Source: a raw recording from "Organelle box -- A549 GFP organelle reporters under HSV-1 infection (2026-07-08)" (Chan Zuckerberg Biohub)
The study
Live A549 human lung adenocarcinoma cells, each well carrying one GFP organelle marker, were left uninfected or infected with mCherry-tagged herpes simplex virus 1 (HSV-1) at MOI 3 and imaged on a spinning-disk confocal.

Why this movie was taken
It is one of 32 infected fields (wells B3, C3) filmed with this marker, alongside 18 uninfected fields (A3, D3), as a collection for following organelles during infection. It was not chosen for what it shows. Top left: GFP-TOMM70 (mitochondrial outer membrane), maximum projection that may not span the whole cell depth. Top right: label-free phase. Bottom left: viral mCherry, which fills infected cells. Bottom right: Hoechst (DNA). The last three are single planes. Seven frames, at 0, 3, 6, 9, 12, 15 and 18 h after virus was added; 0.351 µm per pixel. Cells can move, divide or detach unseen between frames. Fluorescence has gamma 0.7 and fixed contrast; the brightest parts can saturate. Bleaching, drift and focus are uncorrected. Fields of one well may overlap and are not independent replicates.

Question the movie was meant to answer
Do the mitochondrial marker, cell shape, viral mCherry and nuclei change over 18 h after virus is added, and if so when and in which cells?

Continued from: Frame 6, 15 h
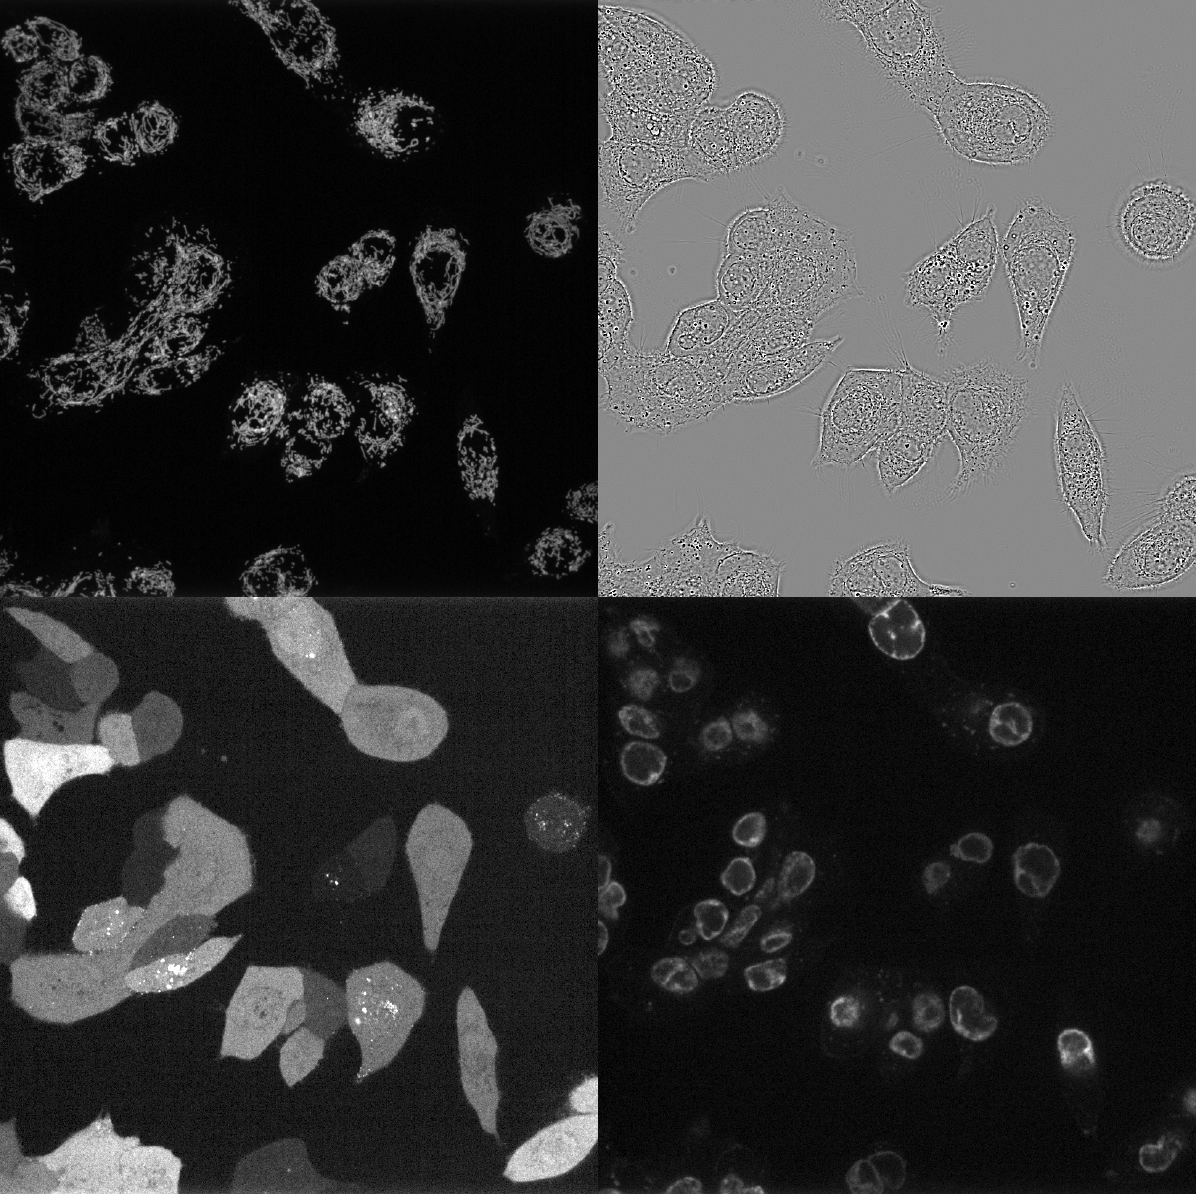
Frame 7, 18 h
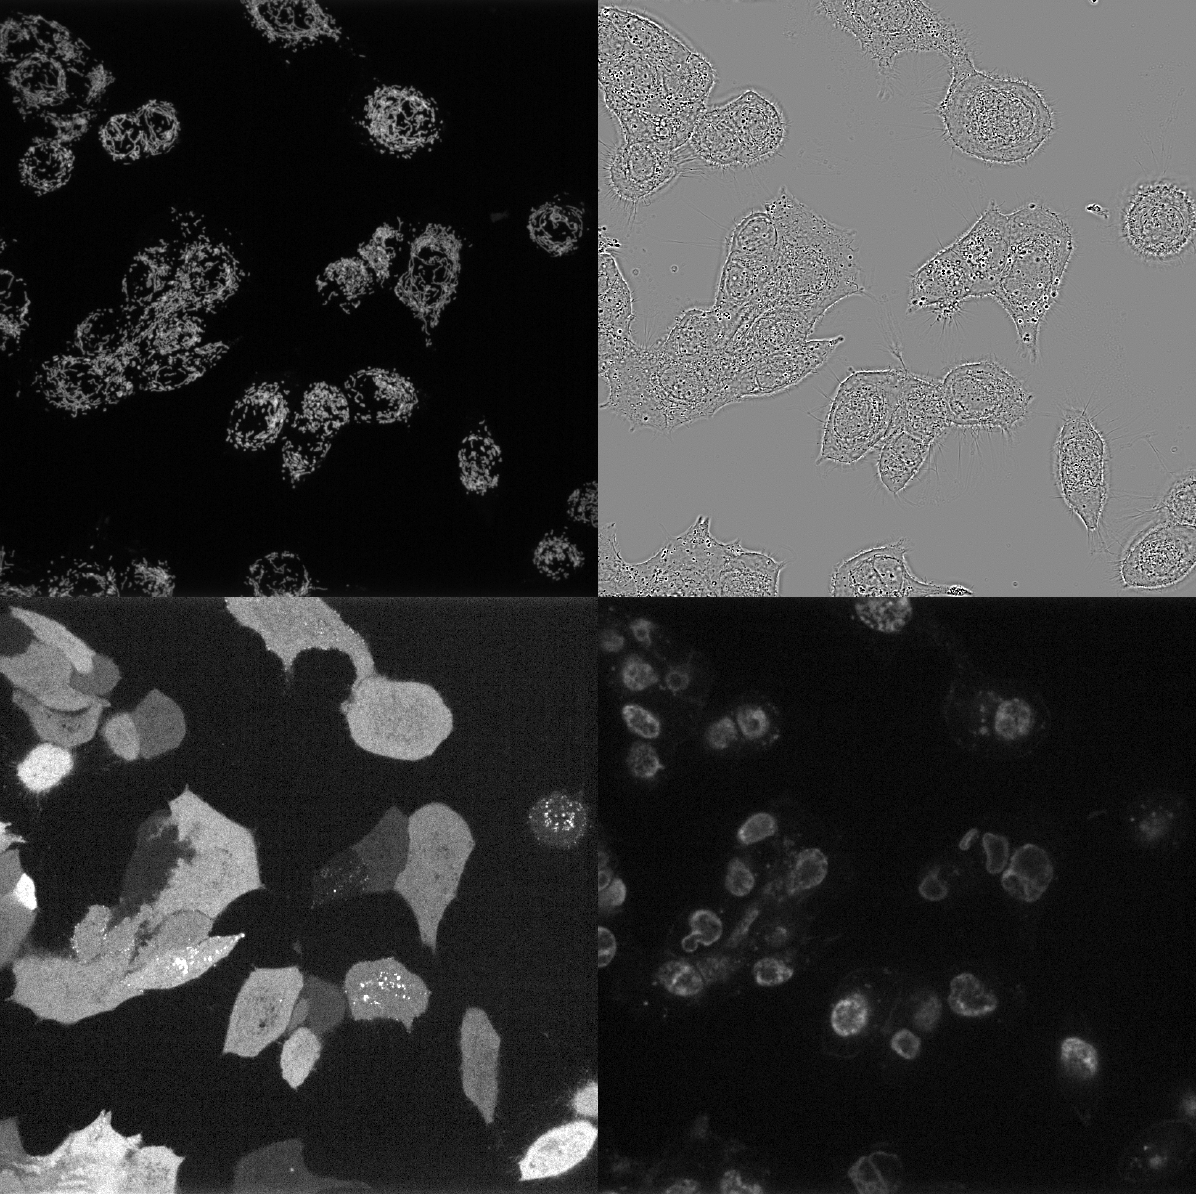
Late infection continues with contraction of individual cells, probably as the cytoskeleton and adhesions fail, although the cell-covered area of the field barely changes. A very bright upper-left cell collapses into a ball, the lower flat cell draws in its tail, leaving retraction fibres, and the spindle-shaped cell near the lower right margin shortens from about 52 to 40 µm. The upper cell pulls back to a narrow bridge with its round neighbour.

Mitochondria gather around nuclei, and the long strands across the left-central group give way to short pieces, favouring fission over fusion, though rounding also compacts the network.

The dim lens-shaped cell in that group nears its neighbours' mCherry level, through its own synthesis or cytoplasmic mixing, while a dim cell's border with its bright neighbour becomes ragged but stays sharp, so these two have not mixed. The central pair differ clearly in mCherry, supporting two cells.

The round upper neighbour keeps the pooled mitochondria, now in one ring around its clear nucleus, as expected after the 15 h fusion. It also matches the upper cell's mCherry across their bridge, so those two may be joining, or simply express alike. Its chromatin and the upper cell's look mottled rather than rimmed, possibly because the focal plane differs.

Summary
HSV-1 delivers its DNA to the nucleus and is known to express genes in a cascade and replicate there, in compartments that push host chromatin aside. No cell had detectable mCherry at 0 h; one was just above background at 3 h and at least four at 6 h. Expression spread through much of the field at 9 h and kept rising to 18 h, unevenly, probably because viral dose and the start of transcription varied. Rim chromatin around dark interiors was clear from 9 h and most common at 15 h, consistent with replication compartments. Mitochondria changed in two steps: tubules became longer and more connected at 3–9 h, though a few rounded cells held fragments, then shortened from 12 h, and short pieces around nuclei predominated by 18 h. Cells contracted mainly between 3 and 9 h, when the covered area fell from about 66% to 50%; the field then nearly held steady while individual cells kept rounding. One bright cell and its dim companion very probably fused between 12 and 15 h, and a left-central group probably joined between 9 and 12 h.

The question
All four features change. mCherry is clearest: absent at 0 h, in a few cells by 6 h, widespread by 9–12 h and in most cells by 15–18 h. Nuclei change visibly from 9 h, with rims in several cells then and many at 15 h. Cell shape and mitochondrial length change earliest, from 3 h, including in mCherry-negative cells. Two uninfected fields (D3, A3) kept spreading and showed neither rim chromatin nor the lengthening, and two other infected fields (C3, B3) shared both chromatin rims and mitochondrial lengthening then shortening, with weaker contraction. These changes therefore go with infection, but start before the reporter shows which cells are infected. Dimming of individual mitochondria is largely shared with controls, so it is not evidence of TOMM70 loss. Three-hour gaps, focus changes and few independent wells still limit attribution.

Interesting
1. Early rounding can reverse. Two lower cells that were round with fragmented mitochondria at 6–9 h are flatter and mCherry-positive at 12–15 h. Uninfected fields do not contract over these hours, so a transient response to virus or inoculum is likelier than imaging stress. The shape change is fairly certain, its cause is not. Compare UV-inactivated-virus wells at 10-minute intervals.

2. Mitochondria lengthen before they shorten. Perinuclear, elongated mitochondria at 8–12 h, with fragmentation after about 18 h, are reported for HSV-1 in other cells (PMC11045090); here both phases seem to start earlier. I am moderately sure, since packing in contracted cells can join neighbouring tubules. Measure DRP1 phosphorylation and track single mitochondria in spread cells.

3. Chromatin remodelling and mCherry level are partly uncoupled. At 15 h, nuclei in the dim left-central region and the dim central pair show rims, so replication may be advanced where the reporter is weak. Because cells probably fuse, mCherry can also mark a cell by mixing rather than by its own viral expression. I am moderately sure; focus and overlap matter. Stain ICP8 and ICP4 with a membrane marker, and take z-stacks.

4. Bright mCherry puncta are prominent in only some cells, including the round right-hand cell with low diffuse signal. They could be viral assemblies or degradative vesicles that concentrate mCherry. The pattern is clear, the identity unknown. Co-stain capsid, LAMP1 and LC3, and test bafilomycin.

